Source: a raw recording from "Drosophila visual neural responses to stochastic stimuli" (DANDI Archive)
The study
The authors image neurons of the motion-detection circuit in the optic lobe of living fruit flies by two-photon microscopy during visual stimulation. They alter ion channel expression in single cell types to ask how the timing of excitatory and inhibitory inputs bears on the speed tuning of motion detection.

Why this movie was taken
It is one of many recordings in the collection, not picked for what it shows, and may be uneventful. It is from a female control fly with no manipulation listed. Mi4 neurons, inhibitory medulla inputs to the direction-selective T4 cells, carry GCaMP6f (brighter when calcium rises; 930 nm excitation). One fluorescence panel. The 59.69 s excerpt (raw frames 10325-11104 of 11369) has 195 frames, each averaging 4 raw frames, about 0.31 s apart at the stated 13 Hz (the series header says 3 Hz, taken to be an error). Scale and stimulus times are not recorded. Stored frames appear already motion-corrected; 125 raw frames shifted by over 8 px were moved back, so black margins and jumps can be processing effects. Smoothing is 1 px, contrast is fixed, and bleaching is uncorrected. Stripes or uniform flicker are probably stray stimulus light. The view may be rotated or mirrored.

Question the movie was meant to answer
How does calcium in Mi4 neurons of a control fly behave over time during a visual-stimulus session?

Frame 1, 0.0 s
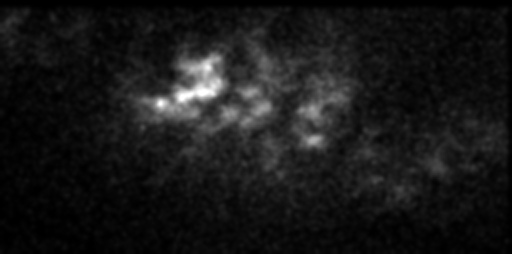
Mi4 neurons tile the fly's medulla roughly one per retinotopic column, so each reports light from a small patch of visual space. Other work shows that they depolarise to brightening (ON responses), with slow, fairly sustained kinetics. They release GABA onto T4 dendrites in layer M10, on the side that motion in T4's preferred direction reaches last. There, the inhibition arrives after the fast excitation from Mi1 and Tm3 for preferred motion, but overlaps and suppresses it for null motion, so Mi4's timing helps set T4's direction and speed tuning. In this control fly, the experiment asks how Mi4 calcium follows the stimulus when channel expression is untouched.

At this moment, Mi4 processes form a broken, slanting band of lumpy patches, probably neighbouring columns' arbors or terminals cut by a thin optical plane. GCaMP6f is brightest in one cluster with compact, bouton-like spots, moderate in the patches beside it, and weak in those farther along the band. The bright cluster may hold more calcium because its columns see light, but more indicator or better focus would look the same. One frame cannot separate these; only rises and falls over time can reveal activity.

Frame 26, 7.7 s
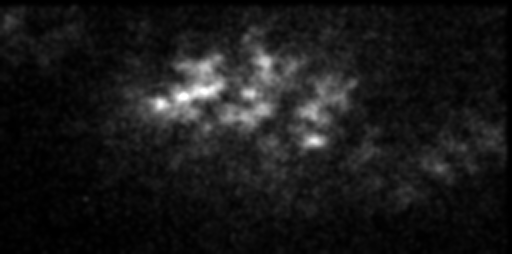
Mi4 calcium seems to be changing column by column rather than across the whole population. The upper lobe of the brightest cluster recovers briefly at 3.7 s, is weakest at about 5 s, and is only partly restored by 7.7 s. The bouton-like strip below it dips and recovers with the lobe, though by less, about a fifth. Over the same seconds, an upper patch in the neighbouring arbors roughly doubles its GCaMP6f signal by 7.4 s, after a dip at 1.8 s that all the arbors share, and a compact spot below it brightens, fades and brightens again.

Because the lobe falls while its neighbour rises, bleaching or stray light cannot explain the pattern alone. Columns viewing different parts of a patterned stimulus would probably do this: brightening depolarises some Mi4 cells and opens their voltage-gated calcium channels, while others repolarise and clear calcium. The arbors keep their outlines and positions, which argues against a change of focus, although a small one cannot be excluded. The strip is displayed close to saturation, so its true swings are probably larger.

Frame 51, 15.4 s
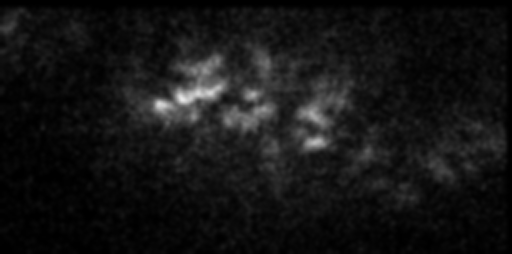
Mi4 calcium keeps rising and falling column by column, now over several seconds. The upper middle patch holds its high level until about 8.3 s, then falls by roughly half by 12.0 s and stays low. Meanwhile the brightest cluster moves on its own schedule: its upper lobe is low at 8.6 s, jumps within about 0.6 s to a high at 9.2 s, is high again from 12.6 to 14.2 s, and drops by 15.1 s. The bouton strip follows the lobe each time. On the far side of the middle arbors, a compact bouton-like spot dims until 10-12 s and recovers by 14.5-15.1 s, just as the cluster falls, and the patch above it recovers with it.

GCaMP6f typically decays within about a second, so the middle patch's low phase probably reflects sustained low calcium rather than slow indicator. Differing local light histories could produce this, with GABA release onto T4 probably varying accordingly, but stimulus times are missing. Because lobe and strip change together, they probably belong to one column or to columns seeing similar light, and the strip's brightness is not just fixed indicator.

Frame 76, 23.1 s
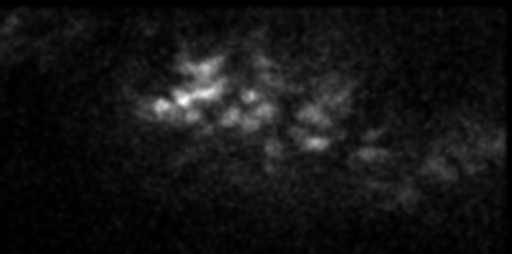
Mi4 calcium rises and falls again, only partly out of step across columns. The upper middle patch ends its long low phase at 16.3 s and climbs to a high at 19.1 s. The brightest cluster reaches a high at the same moment, but then the columns part: the upper patch fades steadily, while the cluster's lobe and bouton strip stay up until 20.9 s, when the compact bouton in the middle arbors peaks. Across the band, the far bouton behaves differently. It is bright from 16 to 19.1 s, loses about a third of its signal by 19.7 s, reaches a low at 21.5 s and recovers by 22.8 s; the patch above it weakens too.

The far bouton's fall while the cluster stays high is hard to explain by bleaching, stray light or one shared focus change. Probably, columns brightened at different moments depolarise separately, and GABA release onto their T4 partners would shift accordingly. A shared drop at 21.2-21.5 s, seen in every arbor, adds a component common to the whole population, such as a change in overall light or a brief small movement. The order alone does not show motion across the eye.

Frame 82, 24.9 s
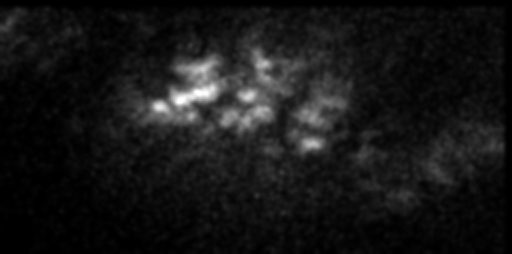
Mi4 calcium now changes together across all the imaged columns, unlike the partly independent changes before. After a shared low at 23.4-23.7 s, the cluster's lobe and bouton strip, the middle arbors, the far bouton and the faint arbors at the band's end all rise within about 0.3 s of 24.0 s, with no clear order along the band. They reach a shared high at 24.3-24.6 s, roughly double the low in most arbors, and begin to ease by 24.9 s.

A light increment covering many columns would depolarise these ON cells together and briefly strengthen GABA release onto T4, and is the likeliest cause, although stimulus timing is missing. Stray light alone would add an even haze, whereas the processes themselves gain by far the most. The arbors keep their arrangement and outlines through the rise, so a move in depth is less likely, though a small one remains possible. Columns still differ in size of response: the upper middle patch and far bouton gain more than twofold, the lobe less.

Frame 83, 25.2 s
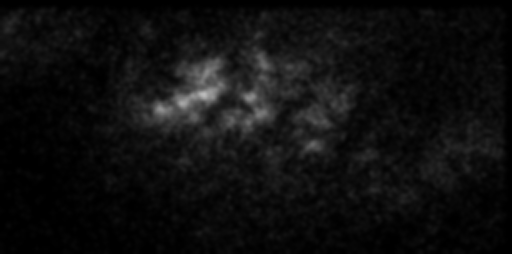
Mi4 calcium is probably falling across the whole imaged population, as the drive that raised it at 24.0 s is withdrawn. Within one 0.31 s frame the cluster's lobe and strip, the middle arbors and the band's end all lose about 40% of their GCaMP6f signal, and the far bouton more than half. Their arrangement stays the same: each arbor can be matched to its position before the fall, displaced by no more than the small registration shift of these frames.

A light decrement, or the end of a bright stimulus, would repolarise all these ON cells together, stop calcium entry through voltage-gated channels and leave pumps to clear what remains. GCaMP6f can follow a fall this fast. GABA release onto T4 would then drop in every column, lifting inhibition from the T4 dendrites. The strip's boutons look slightly softer, which averaging frames registered to different positions would produce. A depth change could also dim everything, so it cannot be ruled out without a second, calcium-insensitive marker, but nothing in the arbors' layout requires one.

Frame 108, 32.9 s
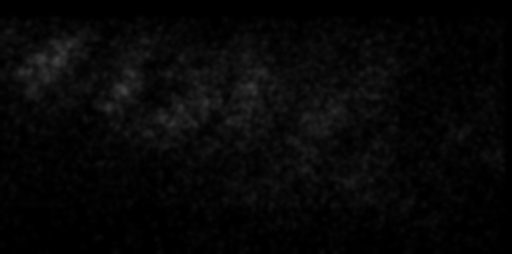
Mi4 calcium has probably fallen to a low resting level in nearly all columns and stays there, as expected of ON cells whose visual field has gone dim. Signal drops smoothly to about a tenth of its earlier level in the bouton strip, and to a seventh to a quarter elsewhere, by 26.5-27 s, then stays flat. The same arbors remain faintly traceable in the same arrangement. They sit displaced by just the width of the black margin, so the wide margin shows registration shifting dim frames, not the brain moving.

At this low level the columns look much more alike than before 25 s. The cluster therefore was not bright merely from more indicator; it held more calcium. A few columns still show weak local changes: arbors at the cluster's end of the band gain about half from 28.3 s and more from 31.4 s, the far bouton brightens at 30.5-31.4 s, and a patch beside the cluster doubles by 32.9 s. These may be local responses to small light changes. Low calcium here would mean little GABA release onto T4 from most of these cells.

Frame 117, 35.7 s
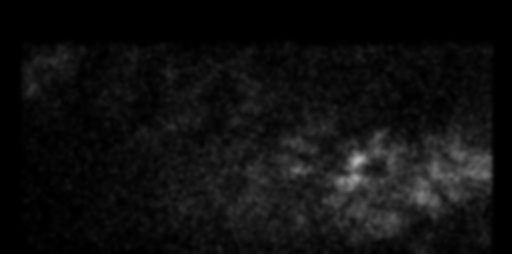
Mi4 arbors at one end of the band are responding strongly while the rest stay at low calcium, after a weaker response at the other end. At 33.2-33.8 s the patch beside the cluster rises about threefold, the upper middle patch about twofold, and the arbors at the cluster's end of the band also gain; the bouton strip, seen as a thin slanting process, changes little. All fall back by 34.2-34.5 s.

From 35.4 s the opposite end lights up. By 35.7 s a bright, branching mesh there has risen about sevenfold and an arbor beyond the far bouton about ninefold, with the far bouton beginning to follow, while the cluster and middle arbors have hardly changed. These columns occupy the same places as the faint arbors seen there before 25 s, so they are probably neighbouring Mi4 columns now receiving light, which depolarises them and opens their calcium channels. The steps in registration shift do not alter the arbors' place in the tissue. A depth change confined to one end would be needed to mimic this, which is less likely.

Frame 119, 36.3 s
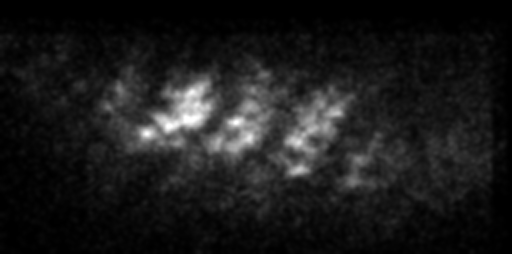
A wave of Mi4 calcium is travelling along the band from the mesh's end toward the cluster, column after column. The mesh rises first, at about 35.4 s, then the arbor beyond the far bouton at 35.6 s, the far bouton at 35.8 s, the far patch and lower middle arbors at 35.9 s, and the cluster's strip and lobe at 36.1-36.2 s. By 36.3 s three lumpy arbors separated by dark gaps, as neighbouring columns would be, are bright, while the mesh and the arbor beyond the far bouton are already fading.

Mi4 maps visual space column by column, so a bright edge or bar crossing the eye would depolarise these ON cells in just this order, and probably did. Each column would then release a pulse of GABA onto its T4 partners in turn, which is the timed inhibition that T4 uses to distinguish directions. The strip climbs about tenfold in 0.6 s. The arbors keep their places in the tissue throughout; only a tilted change of depth could otherwise imitate the order, and nothing here calls for one.

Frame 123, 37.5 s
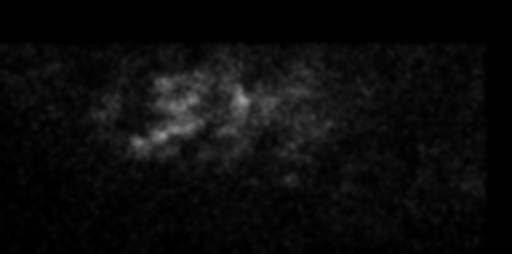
The wave of Mi4 calcium finishes crossing the columns, and each column then clears its calcium in the order in which it responded. The bouton strip peaks at 36.6 s together with the compact bouton and upper process of the middle arbors, and the lobe peaks at 36.9 s. By then the arbor beyond the far bouton and the far bouton have lost most of their signal. The middle arbors fade at 36.9-37.2 s and the strip and lobe by 37.5 s.

Each arbor fades smoothly, with a time constant of roughly 0.4-0.5 s, similar to the population-wide fall at 25 s. That similarity suits repolarisation followed by calcium clearance and GCaMP6f unbinding, and it means the passing light leaves each Mi4 cell active for only about a second. The strip and upper process remain recognisable as they dim. Registration shifts the picture farther as it dims, but the arbors shift with the margin, so this is not evidence of brain movement.

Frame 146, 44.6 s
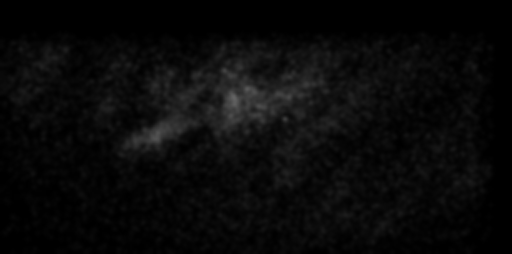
Most of the Mi4 population rests at low calcium for about 6 s, except the bouton strip, which climbs slowly. By 38.5 s the cluster's lobe, the strip and the middle and far arbors are back at the level they held before the wave. The strip then roughly doubles from about 39 s to 44.0 s, its separate boutons becoming distinct while the lobe and middle arbors stay nearly flat. The columns supplying these boutons may be receiving a small, growing amount of light, or may simply depolarise more readily than their neighbours.

By 44.6 s a new response is starting: the upper middle arbor jumps to about two and a half times its level at 44.3 s, and the lobe begins to rise, while the far bouton and the arbors beyond it stay at rest. These upper columns are probably the first to meet a brightening. The smooth, smeared look of the strip in this frame probably comes from averaging frames that were registered to different positions, not from lost focus, because the arbors are sharp in the frames before.

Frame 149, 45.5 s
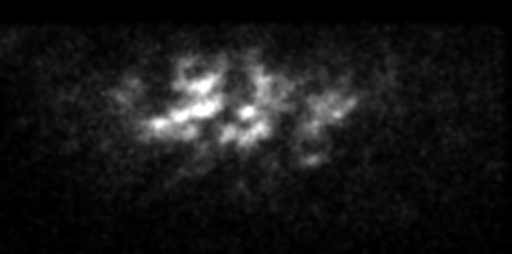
A second wave of Mi4 calcium is crossing the columns, this time starting at the upper middle arbor and cluster and moving toward the far arbors. The upper middle patch rises first, at about 44.7 s, then the lobe and strip at 44.9 s, the middle bouton at 45.1 s, the lower middle arbors at 45.3 s, and the far patch and far bouton at 45.4-45.5 s. The arbors beyond the far bouton are still at rest at 45.5 s. Signals climb about sevenfold to fourteenfold.

Along the band this is the reverse of the wave at 35.4-36.6 s, as a bright edge or bar moving in a roughly opposite direction would produce across the retinotopic array. Mi4 itself is not expected to prefer a direction, and the responses here are of similar size either way; what changes is the order in which columns deliver GABA to T4 dendrites. The upper patch is already fading by 45.5 s as lower boutons peak, as a moving front would leave it. The arbors stay fixed in the tissue while only the registration shift changes.

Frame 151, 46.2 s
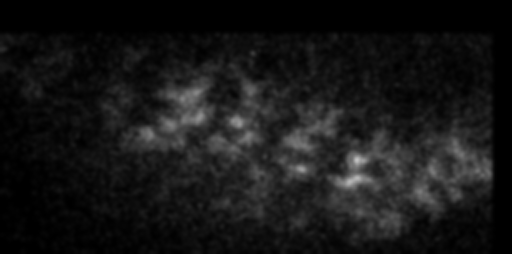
The second wave of Mi4 calcium reaches the far end of the band. By 45.8 s the strip and lobe have lost about a third of their brightness, the far patch and far bouton are at their peak, and the arbor beyond them, with its two compact boutons, has jumped about eightfold from rest. By 46.2 s that arbor is brightest and the branching mesh at the band's end peaks, while the cluster and middle bouton keep fading.

These are the columns that responded first to the wave at 36 s and now respond last, so the order has truly reversed. The front takes about a second to pass from the cluster to the mesh, similar to the first crossing, as a bright edge moving at a similar speed would. Cluster, middle arbors, far arbors, outer arbor and mesh appear together as lumpy units separated by dark gaps, which supports reading the mesh as neighbouring columns in the same layer. Each column's pulse of calcium should bring a matching pulse of GABA release onto T4.

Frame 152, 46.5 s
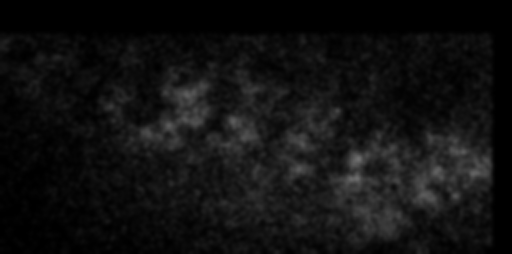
Mi4 calcium is falling in every column, with those reached last by the wave still holding the most. Within 0.3 s the strip, lobe, middle bouton and far bouton lose about 35-45% of their signal, and the arbor beyond the far bouton nearly half. The mesh, which peaked latest, loses only about a quarter.

Registration does not change between these frames and every arbor stays exactly in place, so this is an especially clean view of the decline. Repolarisation of the ON cells, closure of their calcium channels and clearance of calcium fit its speed, which resembles the fall after the first wave. The compact boutons soften partly because they are dimmer against the surrounding haze. A slight change of depth remains possible, but it would not explain why the loss is smallest in the columns that responded last.

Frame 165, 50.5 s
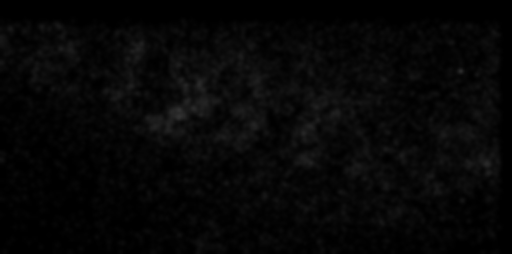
Mi4 columns finish clearing their calcium, then those around the cluster give a small, brief response of their own. All arbors, including the mesh, fall smoothly to near rest by 47.4-47.7 s, with registration unchanged until 47.1 s. From 48.0 s the bouton strip rises, reaching about two and a half times its resting level at 48.6 s with sharp boutons. The curved patch beside it more than doubles at 48.6-48.9 s, the lobe and upper middle patch gain less, and arbors at the cluster's end of the band also brighten. The far bouton does not change.

A weak local brightening, or scattered light reaching these columns, would depolarise only the Mi4 cells that view it. The strip peaks about 0.3 s before the arbors at the cluster's end, but the difference is one frame and too small to show a direction. The signal fades by 49.5 s at a rate compatible with GCaMP6f decay, and the population is back at low calcium by 50.5 s. The arbors keep their layout, so refocusing is not needed to explain it.

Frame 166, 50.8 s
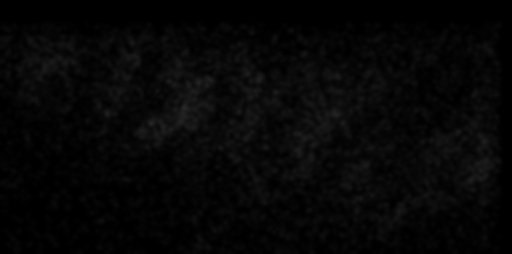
The Mi4 population stays at low calcium, with no clear response. The bouton strip loses a little more signal, a change close to the noise, and its boutons are no longer distinct in this single dim frame. Registration is almost unchanged.

Faint GCaMP6f signal persists along the whole band, and averaged over the surrounding seconds the arbors have the same layout as when they were bright. They are therefore most likely still in focus and dim because their calcium is low, as expected of ON cells receiving little light. GCaMP6f reports such low levels poorly, so this signal cannot tell us how much residual GABA the Mi4 cells release onto T4.

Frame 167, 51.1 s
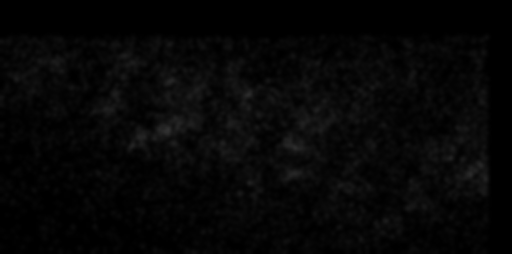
The Mi4 population remains at low calcium; nothing here shows a response. The bouton strip and middle arbors hold the same faint signal as a frame earlier, and the far bouton's apparent rise is within its noise. Registration shifts this frame farther than the last, but the arbors move with the margin by the same amount, so the tissue itself has probably stayed put.

The strip looks like a row of soft lumps again because its weak signal is blurred differently by frame averaging, not because another section of the arbors has come into view. Continued low calcium means that most of these ON cells are still receiving little light, and presumably adding little inhibition to T4.

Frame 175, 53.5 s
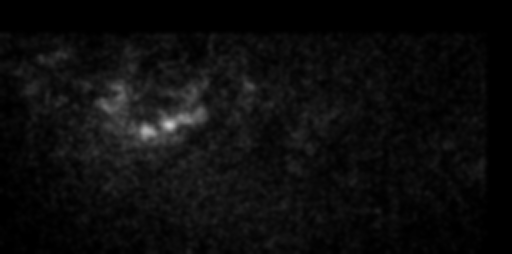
The Mi4 boutons in the cluster's strip are gaining calcium ahead of the rest of the population. The strip is at rest until about 51.4 s, edges up by 52.3 s, then climbs steadily to about two and a half times rest by 52.9 s and nearly five times by 53.5 s. The curved patch beside it joins late and steeply, rising more than threefold between 53.2 and 53.5 s. The lobe and upper middle patch roughly double, while the far bouton and the arbors beyond it stay at rest.

Light reaching the columns at this end of the band would depolarise these Mi4 cells first, so this is probably the start of another response rather than a return to focus. The strip keeps its place and outline as it brightens, and its boutons look sharper because they stand higher above the haze. Its slow rise before the steep step resembles the climb before the wave at 44.6 s: these boutons may receive early or scattered light, or depolarise more readily than their neighbours.

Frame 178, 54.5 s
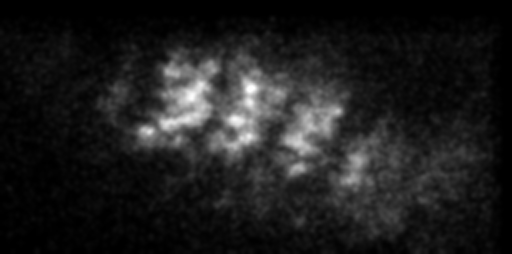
A third wave of Mi4 calcium is crossing the band from the cluster's side toward the mesh. The curved patch beside the cluster rises first, at about 53.4 s, then the bouton strip and lobe at 53.6-53.8 s, the middle bouton and lower middle arbors at 54.0 s, the far bouton, far patch and arbor beyond at 54.1-54.3 s, and the mesh from about 54.4 s. The strip and curved patch are already fading at 54.5 s while the far columns peak.

This broadly repeats the direction of the wave at 45 s, though the entry point differs: the curved patch and strip lead here, whereas the upper middle patch led then. A bright edge or bar crossing the retinotopic array at another angle would do this. Strip to strip, the waves are about 9 s apart and of similar size, which suggests a repeated visual stimulus rather than chance movement. Mi4 columns would again release GABA onto T4 in sequence. The arbors rise in fixed places, with no sign of sections of tissue arriving or leaving.

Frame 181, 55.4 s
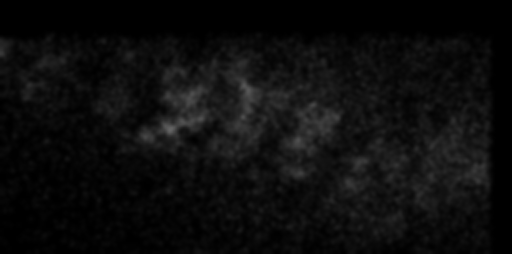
The third wave of Mi4 calcium reaches the band's end and dies away. At 54.8 s the mesh and the arbor beyond the far bouton peak, and the far patch is still high, while the cluster has already fallen by about half; by 55.4 s every column is fading. The order of fading follows the order of response, as it did after the earlier waves.

Each arbor again declines with a time constant of roughly 0.4-0.5 s, which fits repolarisation, calcium clearance and GCaMP6f decay in ON cells that a bright edge has just passed. At 55.1 s the middle boutons are distinct in their earlier arrangement but much dimmer, so the signal has fallen while the same section stays in view. The slanting smear at 54.8 s is probably an effect of averaging frames registered to different positions. As inhibition from each Mi4 column ends within about a second, its influence on T4 should be similarly brief.

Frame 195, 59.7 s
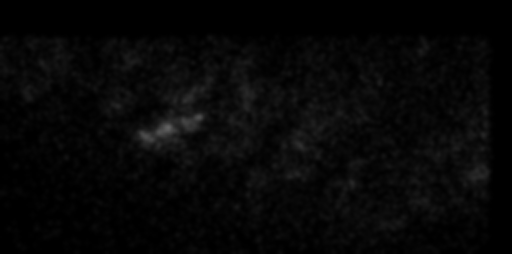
Most Mi4 columns return to low calcium, while the bouton strip rises slightly on its own. By 56.6 s all the arbors are close to rest. The strip stays there until 58.2 s, then rises by about half within 0.3 s and holds that level, ending at 59.7 s less than twofold above rest, with its boutons distinct. The lobe, middle arbors and far arbors do not change with it, and the strip keeps its place relative to them.

This small, local rise resembles the strip's gains before the waves at 45 and 54 s, so its columns may be receiving weak or scattered light, or may depolarise more readily than their neighbours. Brighter than rest is still far below the strip's level in the first 25 s. Across the excerpt, Mi4 calcium was high and fluctuated column by column at first, fell everywhere at about 25 s, and then rose only in brief, ordered waves. Without stimulus times, the light that drove these changes remains an inference.

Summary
Mi4 neurons, about one per medulla column, depolarise to brightening in their patch of visual space and release GABA onto T4 dendrites. Other work shows that this inhibition shapes T4's direction and speed tuning (PMC5435463, PMC8891015). From 0 to about 23 s, Mi4 calcium was high in the brightest columns and fluctuated partly independently between neighbours. An upper middle arbor roughly doubled by 7.4 s, fell by 12.0 s and stayed low until 16 s, while the brightest cluster peaked at 9.2, 13-14 and 19-21 s.

All columns then rose together at 24.0-24.6 s and fell together from 24.9 s, to about a tenth of the earlier level in the cluster's bouton strip. The same arbors stayed faintly visible in the same layout. Three brief waves of calcium followed, crossing the band in about a second: from the mesh's end to the cluster at 35.4-36.9 s, and from the cluster's side to the mesh at 44.6-46.2 s and 53.4-54.8 s. Each column then faded with a time constant of roughly 0.4-0.5 s. The large shifts of the picture after 25 s are a registration effect in dim frames: the arbors are displaced by the same amount as the black margins, so the brain itself did not visibly move sideways.

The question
The movie answers the question well in outline. Mi4 calcium in this control fly first fluctuates over several seconds, partly out of step between columns, then drops to a low rest, then rises about sixfold to fourteenfold in short pulses that pass from column to column. The pulses recur about every 9 s and run in opposite directions along the band, as bright edges or bars crossing the eye would produce in a retinotopic array of ON cells. The shared step at 24-25 s suggests a change of stimulus. Stimulus times are missing, so light as the cause is inferred, and response latency and speed tuning cannot be measured. The decay is an upper limit set partly by GCaMP6f and by 0.31 s frames. Depth changes cannot be wholly excluded without a calcium-insensitive marker, and one control fly offers no comparison with altered channels.

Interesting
First, waves of Mi4 calcium crossed the same columns in opposite orders (35.4-36.9 s against 44.6-46.2 s) with similar size and duration. Mi4 would thus deliver GABA to T4 in a sequence set by motion direction while being non-directional itself. I am fairly confident of the waves, less so of their cause. Repeating edges of known direction and speed would give each column's delay.

Second, the cluster that was bright before 25 s was bright mainly because of calcium. At rest its strip fell about ninefold and looked like its neighbours, whereas arbors at the cluster's end of the band changed little. Some columns were therefore held at sustained high calcium for at least 24 s, probably with sustained inhibition of their T4 partners. Confidence is moderate. Receptive-field mapping would show whether only those columns viewed the stimulus.

Third, the bouton strip rose slowly by itself before the waves at 45 and 54 s and again from 58.5 s. It may receive early or scattered light, or depolarise more readily than its neighbours. Confidence is low. Voltage imaging of Mi4 with a recorded stimulus trace would separate these.

